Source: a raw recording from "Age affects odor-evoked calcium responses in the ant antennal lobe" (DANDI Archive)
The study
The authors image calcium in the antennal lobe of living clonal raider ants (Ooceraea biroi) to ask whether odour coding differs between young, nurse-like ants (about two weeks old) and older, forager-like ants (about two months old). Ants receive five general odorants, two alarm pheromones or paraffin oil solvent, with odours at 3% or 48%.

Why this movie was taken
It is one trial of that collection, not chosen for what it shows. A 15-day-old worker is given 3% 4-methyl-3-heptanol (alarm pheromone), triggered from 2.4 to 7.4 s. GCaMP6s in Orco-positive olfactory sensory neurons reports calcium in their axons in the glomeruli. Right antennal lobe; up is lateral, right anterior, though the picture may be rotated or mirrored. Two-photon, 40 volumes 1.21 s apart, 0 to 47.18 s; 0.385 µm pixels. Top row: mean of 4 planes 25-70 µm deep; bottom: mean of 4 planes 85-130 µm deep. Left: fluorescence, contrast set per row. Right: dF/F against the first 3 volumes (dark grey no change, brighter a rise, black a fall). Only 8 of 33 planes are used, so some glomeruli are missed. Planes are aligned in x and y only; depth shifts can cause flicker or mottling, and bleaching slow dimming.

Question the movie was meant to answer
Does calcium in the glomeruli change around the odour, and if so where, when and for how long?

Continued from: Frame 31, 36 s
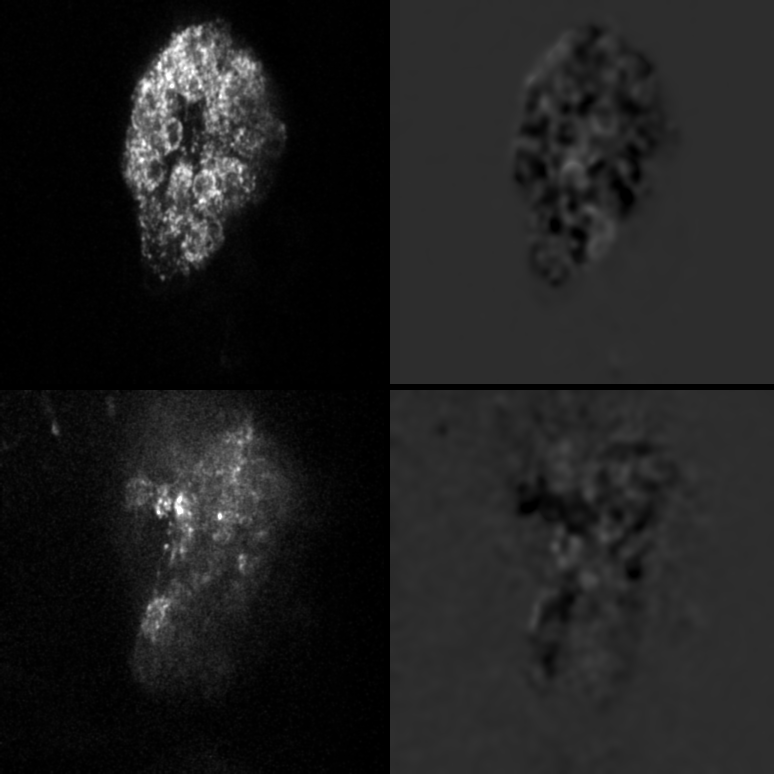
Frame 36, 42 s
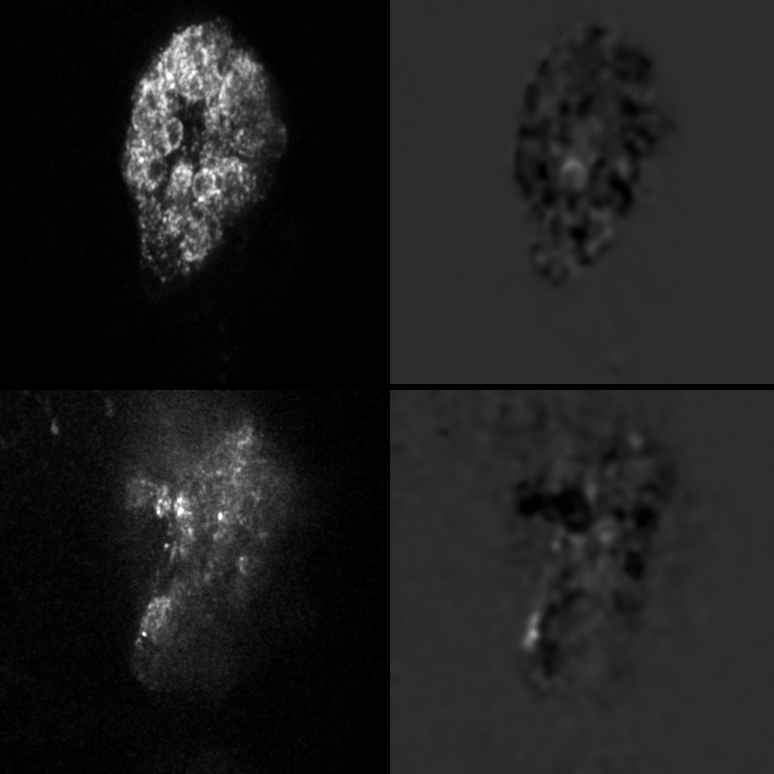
The lobe probably keeps wobbling around its offset depth, while one deep spot brightens more steadily, too late and too local to be a clear odour response. The shallow marginal rise near the tapered end is nearly gone at 39 s, returns at 40 s, vanishes at 41 s and is faint at 42 s, again like an edge slipping in and out of section.

The deep spot lies on the outer edge of the glomerulus toward the tapered end. It appears at 40 s, about 33 s after the odour command ended, and grows through 42 s, when GCaMP6s shows a single bright punctum there. Because it does not follow the shallow alternation, calcium entering one axon or varicosity is possible. But the rest of the glomerulus does not brighten, and the same place also flashed for one volume during the 17 s displacement, so a bright terminal drifting into the section is likelier.

The rise beside the core fills out by 42 s, but mainly as a cap, with falls around it. The lobe as a whole is now about 8% dimmer than at the start, which bleaching could explain.

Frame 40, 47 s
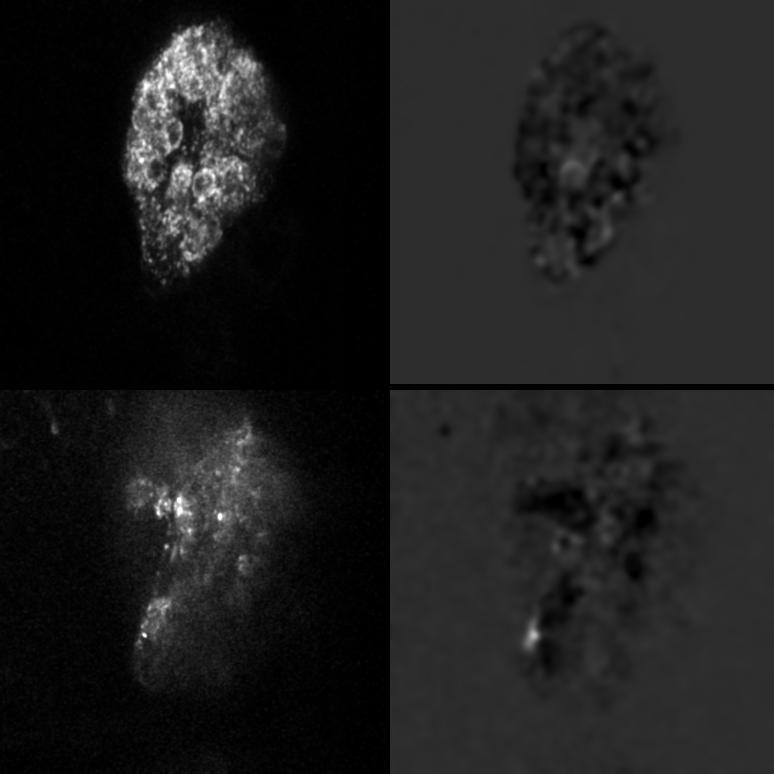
The lobe ends the trial still wobbling around its offset depth, and no glomerulus brightens as a whole. The deep spot brightens a little further by 44 s, then holds to 47 s, with its single bright punctum. Sustained calcium in one varicosity could hold it there, but a fall persists along the inner side of the same glomerulus and is broader by 47 s. A rise on one edge and a fall on the other fit a shifted section better than active terminals. In the shallow lobe, the rise beside the core remains a weak cap, and at 47 s thin rims reappear beside falls near the tapered end. The far-corner glomerulus at the deep tapered end no longer stands above rest.

Across the trial, that far-corner glomerulus is the only sampled one with a probable odour response: it filled from 10 s and faded by about 29 s. The rest of the lobe changed mainly through displacement and slow dimming. Other responding glomeruli may lie in the unused planes, and the displacement late in the odour window could have hidden a small or brief response.

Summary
Olfactory sensory neurons that share a receptor converge on one glomerulus, where odour-evoked spikes should let calcium into their terminals and brighten GCaMP6s. One dim glomerulus-sized patch, at the far corner of the deep tapered end, probably did so. It filled smoothly from 10 s, stood about 35-40% above rest at 10-15 s, flickered with movement at 16-18 s, was bright again at 19 s and faded by about 29 s. Everywhere else, the lobe mainly shifted in depth. Rises and falls appeared together at 6-7 s, late in the odour window, and largely collapsed by 8 s. The lobe was quietest at 10 s, then drifted. Larger displacements at 17-18 and 34-35 s returned the shallow lobe to much the same displaced section as at 6-7 s, with returns at 19 and 36 s. By 40 s the lobe was about 8% dimmer at both depths, partly perhaps from bleaching. Three local changes outlasted single displacements: a cap-like rise beside the core, a slowly growing fall over the deep bright terminals, and a deep spot that appeared at 40 s and stayed to 47 s.

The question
Probably yes, in one sampled glomerulus, with moderate confidence. Calcium there rose from about 8-10 s, 6-7 s after the trigger, and lasted about 15-20 s, well past the odour command. The same place brightened more strongly in another trial of this pheromone on this ant, and similar places did so in two other ants. It also rose with 3-hexanone, so it is not specific to the pheromone, and without a solvent trial I cannot exclude airflow. The lag is plausible: 3-hexanone drove a strong response across much of this ant's deep lobe, starting only at about 7 s and still present at 47 s. Those glomeruli stayed flat here at 8-15 s, so a strong response across many sampled glomeruli is unlikely. The 6-7 s pattern was probably displacement, which also pushed the responding patch below rest and could hide its true onset. The unused planes could contain other responding glomeruli.

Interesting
1. The response outlasted the odour command by up to 20 s. Odour may linger in the airstream, or terminals may hold calcium; in flies, calcium in these terminals can stay high on long timescales (PMC6581506). My confidence in either is low. Measuring odour at the antenna with a photoionisation detector while imaging would separate them.

2. The lobe shifted 2-4 s after the trigger in all three trials I compared on this ant, two with pheromone and one with 3-hexanone. The ant may be reacting to odour or airflow rather than to alarm pheromone as such; my confidence is low to moderate, since similar displacements came at 17-18 and 34-35 s. Filming the body and antennae during repeated odour and solvent trials would test this.

3. Several glomeruli, including those beside the core, have bright rims and dark centres. Sensory terminals may concentrate in the outer layer, as some do in honeybees (PMC4148592); I am moderately confident. Real calcium could then look rim-shaped, so some rims I put down to displacement may hide weak responses. A calcium-insensitive second fluorophore and three-dimensional alignment of all planes would separate these.

